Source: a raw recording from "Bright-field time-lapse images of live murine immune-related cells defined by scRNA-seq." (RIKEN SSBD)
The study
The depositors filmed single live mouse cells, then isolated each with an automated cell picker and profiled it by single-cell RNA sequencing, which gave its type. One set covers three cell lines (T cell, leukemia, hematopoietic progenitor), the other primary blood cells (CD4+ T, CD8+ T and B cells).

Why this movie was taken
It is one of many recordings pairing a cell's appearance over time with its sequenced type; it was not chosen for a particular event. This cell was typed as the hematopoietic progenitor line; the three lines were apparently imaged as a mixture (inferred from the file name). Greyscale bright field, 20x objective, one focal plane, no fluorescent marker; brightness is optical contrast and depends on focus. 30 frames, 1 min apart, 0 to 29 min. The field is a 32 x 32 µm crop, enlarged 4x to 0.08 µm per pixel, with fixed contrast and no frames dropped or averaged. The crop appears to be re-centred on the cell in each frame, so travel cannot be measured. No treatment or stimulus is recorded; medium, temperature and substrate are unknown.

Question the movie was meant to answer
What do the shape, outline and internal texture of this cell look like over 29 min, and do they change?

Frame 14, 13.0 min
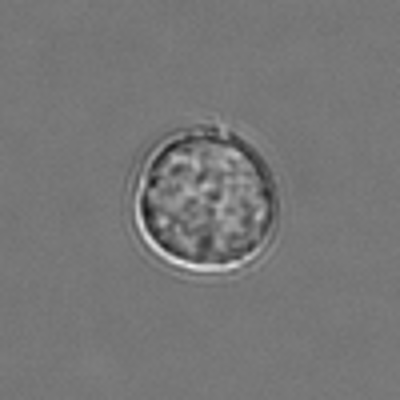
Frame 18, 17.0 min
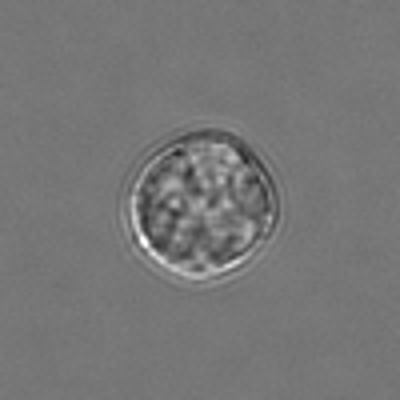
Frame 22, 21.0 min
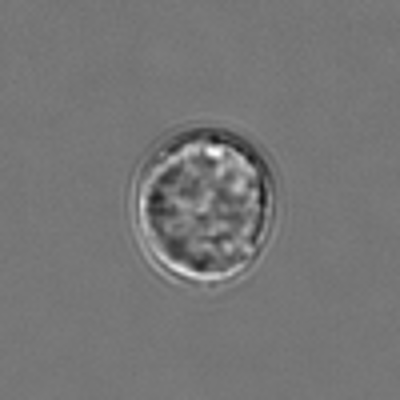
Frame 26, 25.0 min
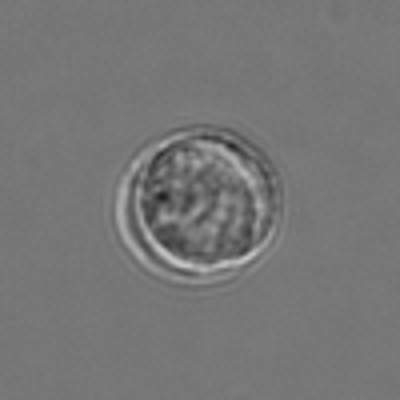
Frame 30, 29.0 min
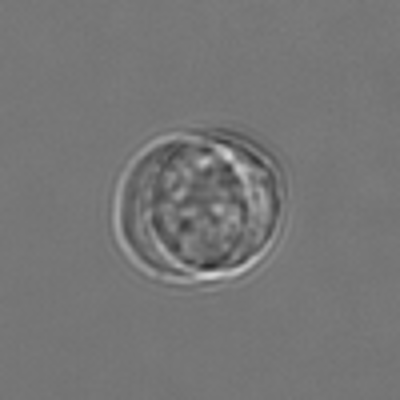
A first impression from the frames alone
Both outlines look similarly focused, which is awkward for two stacked spheres. At 26 min both outlines are crisp and have similar bright-outside, dark-inside rims, including where each runs across the other. Geometry: two separate solid spheres about 10.5 µm wide with centres only 3 µm apart in the plane must be about 10 µm apart in height, so their equators should not both be sharp at 20x unless the depth of field is large. Inference: the clear object is flattened, wraps or encloses part of the granular body, or is a membrane sac indented by it. This constraint favours a balloon or envelope over a second intact round cell.

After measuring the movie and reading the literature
Clear lobe across a cell, probably a blister
In one of six films examined, a clear, cell-sized lobe appears beside and across a round blood progenitor cell; at 26 min three of the four left and right edges are equally sharp, which fits a blister better than a second round cell stacked 10 µm away, but the optics needed to prove this are not recorded.

A decisive test is missing: no z-stack, membrane dye or viability marker exists, and the record gives neither the NA nor the condenser setting. What follows concerns one event, in 1 of 6 movies.

A rounded mouse haematopoietic progenitor acquires a clear lobe about 22 min into filming. One frame earlier nothing lies beside it; by 26 min the lobe reads as a full circle nearly as wide as the cell, lying across it. The outlines measure 10.0 x 11.0 µm (clear) and 10.0 x 11.4 µm (granular), 3.2 µm apart. The clear crescent has less than half the texture of the granular one (SD 9.3 against 22.1).

The first reader said both outlines look similarly focused. At 26 min this holds for three of four left and right edges: each has a bright-to-dark distance of 0.64 µm, against about 1.4-1.5 µm in a cell that looks defocused. That distance is only two camera pixels, so small focus differences are hidden. The granular body's right edge does not match: broad, dark, almost without a bright rim. A milder asymmetry preceded the lobe. Later frames were not profiled.

The geometric argument was that two such spheres must differ by about 10 µm in height and should not both be sharp. In simulations at NA 0.75 with narrow illumination it holds: stacked spheres fail (3.2 µm), while two of five cap or bag models match (0.64-0.72 µm). It weakens elsewhere: at NA 0.45 nothing matches, one setting ties the stack with a bag, and at NA 0.75 with wide illumination overlapping spheres 7 µm apart beat most caps and bags. No model included the body's tilt or granules.

A single focal plane superimposes objects at different heights, so crossing outlines do not show that they are joined. Enlargement from 0.32 µm pixels limits the rim ruler, and one frame per minute with a re-centred crop hides how the lobe arrived. None of this explains away the second outline. A blister of the cell itself remains my preferred reading; a flattened ghost or sac stuck to it is the main rival. One enclosing envelope is unlikely at 26 min because each outline sticks out beyond the other.

I do not read death from the film: body texture falls but recovers, and the larger area includes the lobe. None of the five other movies shows a comparable pair of outlines, apart from a possible faint crescent in one. Nearest in print is membrane ballooning in dying cells (PMC5216131); persistent single blebs occur in living progenitors (PMC4328143). This is probably an ordinary event, and the optical argument is sensible but only partly borne out.

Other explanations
1) Separate flattened cell, ghost or membrane sac that drifted in and stuck, about 0.25. For: same rim optics as a blister; one frame per minute and a re-centred crop hide arrival. Against: nothing else in the 32 µm crop in frame 22; the lobe stays attached for 8 frames.
2) Second intact round cell stacked above or below, about 0.08. For: two cell-sized outlines; one optical setting does not separate it. Against: needs about 10 µm of height; A is much less textured; fits badly at three of four optical settings.
3) Smooth envelope round a granular core, about 0.04 at 26 min. Against: each outline protrudes beyond the other. A single outer ellipse of about 13 x 11 µm does fit frames 29-30, so it is more open there.
4) Division, under 0.02: unequal texture and no furrow sequence seen.
5) Doubled or blended image, under 0.02: granules not doubled, outlines differ in texture.

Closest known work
Nearest: PMC5216131 (passages opened), mouse macrophages and 293T cells whose plasma membrane balloons in secondary necrosis or pyroptosis, after blebbing in macrophages. Same: a large membrane balloon. Differs: induced death, LDH release measured. Left as new: only an unprompted example in one progenitor-line cell, without a death marker.
PMC3720895 (passages opened): swelling and necrotic blebs ('blisters') after electric pulses; deliberate permeabilisation, dye uptake.
PMC4328143 (passages opened): zebrafish progenitors in suspension form a persistent balloon-like stable bleb; LPA-induced, live, polarised.
PMC9337749 (passages opened): review; large leading-edge blebs that do not retract.
PMC7028084 (passages opened): blebbing primary T lymphocytes with bleb size measured; Arp3 reduced.
PMC6551822 (opened; title and abstract start only): necroptotic bubbles; lead only.

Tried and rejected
Two full spheres 10 µm apart: no focal plane gave 0.64 µm at any of four optical settings, but neither did any model at three of the four, so this is not a clean rejection. Enclosing envelope at 26 min: contradicted by crossing outlines. Circle fit in frame 23 (7.7 µm) used body-edge points and is discarded. Ellipse fits in frames 23-26 and 28-30 gave competing solutions, so no time course of lobe offset is claimed. Height from rim width: depends on unrecorded NA and condenser. Falling texture and rising area as evidence of swelling or death: withdrawn, because texture recovers and area includes the lobe. Lobes in other movies: none with a complete second outline.

